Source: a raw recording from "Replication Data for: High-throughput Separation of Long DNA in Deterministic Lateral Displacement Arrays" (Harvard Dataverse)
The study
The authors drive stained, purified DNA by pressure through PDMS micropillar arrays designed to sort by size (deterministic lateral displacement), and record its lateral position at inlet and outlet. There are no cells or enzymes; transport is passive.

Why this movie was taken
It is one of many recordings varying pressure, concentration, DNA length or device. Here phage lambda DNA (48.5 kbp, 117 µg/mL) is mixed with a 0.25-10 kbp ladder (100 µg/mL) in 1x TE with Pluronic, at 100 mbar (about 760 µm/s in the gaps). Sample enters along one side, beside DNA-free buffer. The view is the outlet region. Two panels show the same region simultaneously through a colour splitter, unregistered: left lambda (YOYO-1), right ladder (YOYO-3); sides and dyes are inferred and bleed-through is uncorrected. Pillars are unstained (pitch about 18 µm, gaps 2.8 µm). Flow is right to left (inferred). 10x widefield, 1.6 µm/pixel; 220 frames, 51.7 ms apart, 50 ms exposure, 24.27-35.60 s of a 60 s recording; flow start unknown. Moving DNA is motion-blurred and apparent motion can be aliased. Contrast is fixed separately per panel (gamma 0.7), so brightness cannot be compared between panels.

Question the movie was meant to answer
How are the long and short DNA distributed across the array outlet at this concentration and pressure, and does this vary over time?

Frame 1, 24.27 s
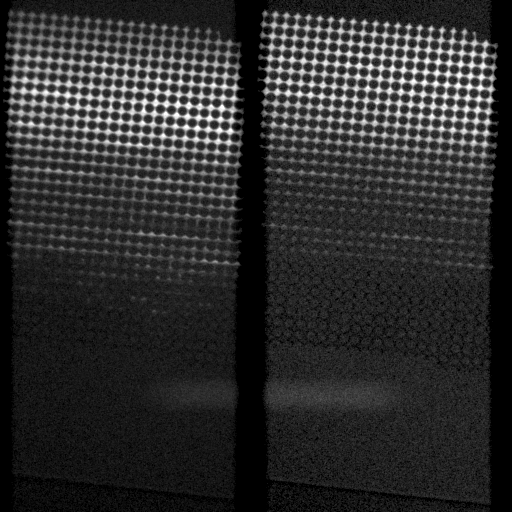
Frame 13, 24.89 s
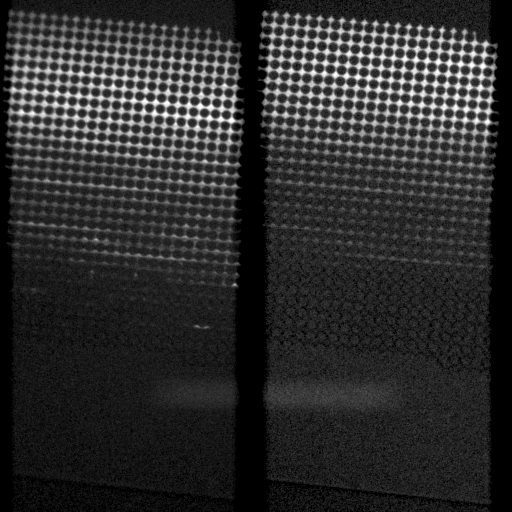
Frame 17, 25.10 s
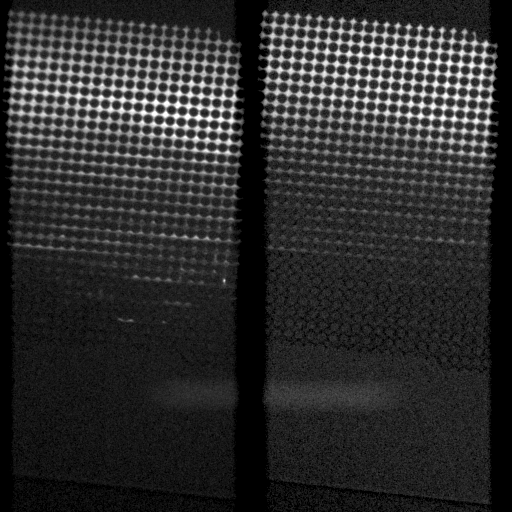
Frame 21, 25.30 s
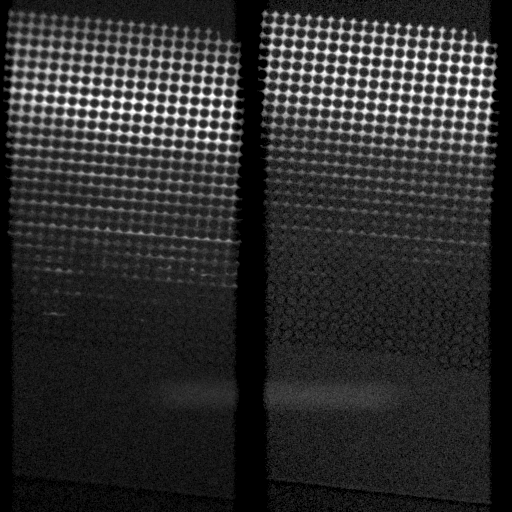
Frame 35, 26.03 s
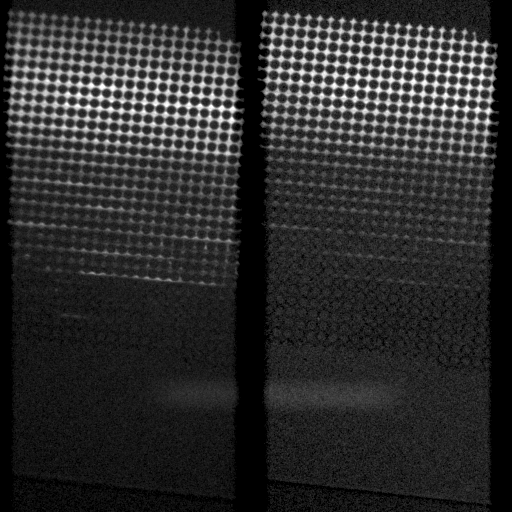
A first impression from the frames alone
Ladder-panel signal follows lambda with a ratio that depends on crowding. The ladder edge widens and narrows with the lambda edge, and faint ladder-panel lanes match fringe trains. The summary gives ladder-panel change per unit of lambda as about 0.6 in the core, 0.3-0.45 in the fringe and 0.1-0.2 for isolated objects. Linear bleed-through would give one ratio. Short DNA carried within crowded lambda, a shared supply change or dye exchange could explain the excess; the fringe is most informative because unaided short fragments should rarely reach it.

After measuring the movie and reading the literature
Short-DNA channel follows long-DNA streaks
In a device meant to separate long from short DNA, the short-DNA colour channel brightens in step with long-DNA streaks, in the outer fringe about twice as much as for equally bright isolated long-DNA objects, so some short DNA probably travels sideways with the long, although no single-dye control was available to prove it.

No single-dye control was available, so leakage of lambda light into the ladder panel is judged from isolated lambda objects, not measured directly.

This array should push long lambda DNA sideways and leave short ladder DNA near the feed wall. The reader noticed that the ladder panel follows the lambda panel with a ratio that falls from core to fringe to isolated objects. That is correct. Ladder-panel change per unit of lambda falls from about 0.7 in the core to 0.38-0.45 in the fringe and 0.10 for isolated objects, above time-shifted nulls. It falls the same way in 2 of 2 movies at this lambda concentration, and survives three assumed gammas.

The stronger test holds brightness and position fixed. At y275-300, compact objects (n=33) have a ratio of 0.185 and trains (n=36) 0.367, with separate intervals under either background. Elsewhere it is less clean. Counting the usual background, trains exceed compact objects in 2 of 3 bands here, 4 of 4 in one dilute movie and 1 of 4 in another; a stricter local background lowers these to 1, 3 and 0. One movie had too few compact objects, and one was not tested.

The reader's word 'crowding' is not established. At a given position the ladder signal rises almost linearly with lambda, and occupied neighbouring lanes make no difference in the outer fringe, although dim events do have lower ratios. Position is the firmest predictor. Inside the stream the fluctuation ratio is near, usually somewhat below, the time-averaged composition. The simplest reading is that trains are pieces of mixed stream pushed outward. Entanglement of short with long DNA is untested and not excluded.

In dilute lambda at 500 mbar both DNAs share the same rows, yet the slope is about zero, so overlap alone does not produce co-fluctuation. One dilute movie at 100 mbar does show it, so high bulk lambda is not clearly required. Dye exchange remains the main rival.

Could the recording have made this? The movie is a middle 11 s excerpt, 8-bit, smoothed, with 50 ms blur. Blur can turn moving objects into longer streaks, and the excerpt says nothing about the other 49 s; neither would create a two-fold ratio difference at equal brightness and position in simultaneous panels, but an incorrect black level could alter the values.

The source paper already reports lost separation at this concentration and suggests that lambda carries short fragments. Related work shows viscoelastic waves mixing two colours of long DNA. What remains new is the frame-by-frame, position-resolved ratio: a modest extension of a published result.

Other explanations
1. Linear bleed-through only. For: zero lag; every class of lambda object has some ladder-panel signal. Against: compact objects span 0.158 to 0.356 by position, and trains exceed compact objects at y275-300; seven-fold gradient. About 4%.
2. Nonlinear detector or display response. Against: similar peak brightness gives different ratios; gradient survives three gammas. About 3%.
3. Dye exchange (YOYO-3 onto lambda). For: isolated objects seem to have a higher ratio in the dilute sample, where ladder outweighs lambda 27:1 (about 0.16-0.18 v 0.07-0.11 count units). Against: uniform exchange predicts equal ratios for train and isolated lambda; YOYO redistribution is described as slow at low salt. It could set the floor, or trains if bright isolated objects are atypical lambda. About 17%.
4. Shared supply or stream wobble. For: slopes near local composition. This is still real ladder in the parcel; not excluded. The near-zero slope at 500 mbar dilute shows that overlap alone is not enough.
5. Entangled or hydrodynamic carriage. For: train/compact difference. Against: no neighbour-lane effect in the outer fringe, near-linear response, and the contrast also in one dilute movie. Not excluded.
6. Selection of compact events when the stream has withdrawn, biasing their background. Tested: side background leaves y275-300 intact (0.171 v 0.345) but makes y220-260 overlap (0.360 v 0.429). It may explain part of the contrast there.

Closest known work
Nearest, opened: PMC9611613 (the source). Same: mean co-displacement of ladder with concentrated lambda, and the carriage idea. Left as new: frame-by-frame co-fluctuation, its fall with lateral position (2 of 2 concentrated movies), and the train/compact contrast (7 of 11 bands).
PMC10603618 (passages read): two lambda solutions, YOYO-1 and YOYO-3, colour splitter; viscoelastic waves in pillar arrays mix side-by-side streams. Same: elastic fluctuations carry both colours laterally. Differs: both colours are long DNA at 400 µg/mL, no size sorting.
PMC10893274 (passages read): concentration fluctuations of 400 µg/mL lambda in pillar arrays; one species.
PMC3799460 (passages read): slow YOYO equilibration on DNA; bears on dye exchange only.
PMC5827740 (search abstract only): viscoelastic fluid shifts the DLD critical size; particles, not co-transport.

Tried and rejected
Ordinary least-squares slopes were rejected because lambda noise lowers them (0.557 v 0.657 at y100-120). The first event analysis was not brightness-matched. The matched one resampled single events, although neighbouring frames are not independent, and could be biased by stream withdrawal; a check replaces it with block resampling and a second background. My earlier statement that more than half of the train signal is not leakage was too wide: against compact objects at the same position the excess is about half at y275-300, a quarter at y220-260 and unresolved at y260-275. Bleed-through compared between movies through photon-transfer contrast is suggestive only, because lamp and black level are unknown. Composition ratios in the dilute movie are unreliable because the lambda background is poorly defined. A ladder lag was looked for and not found. In 009, slopes beyond y220 are too noisy to use. Searches for long DNA dragging short DNA or crowding-induced co-displacement in DLD found nothing closer.

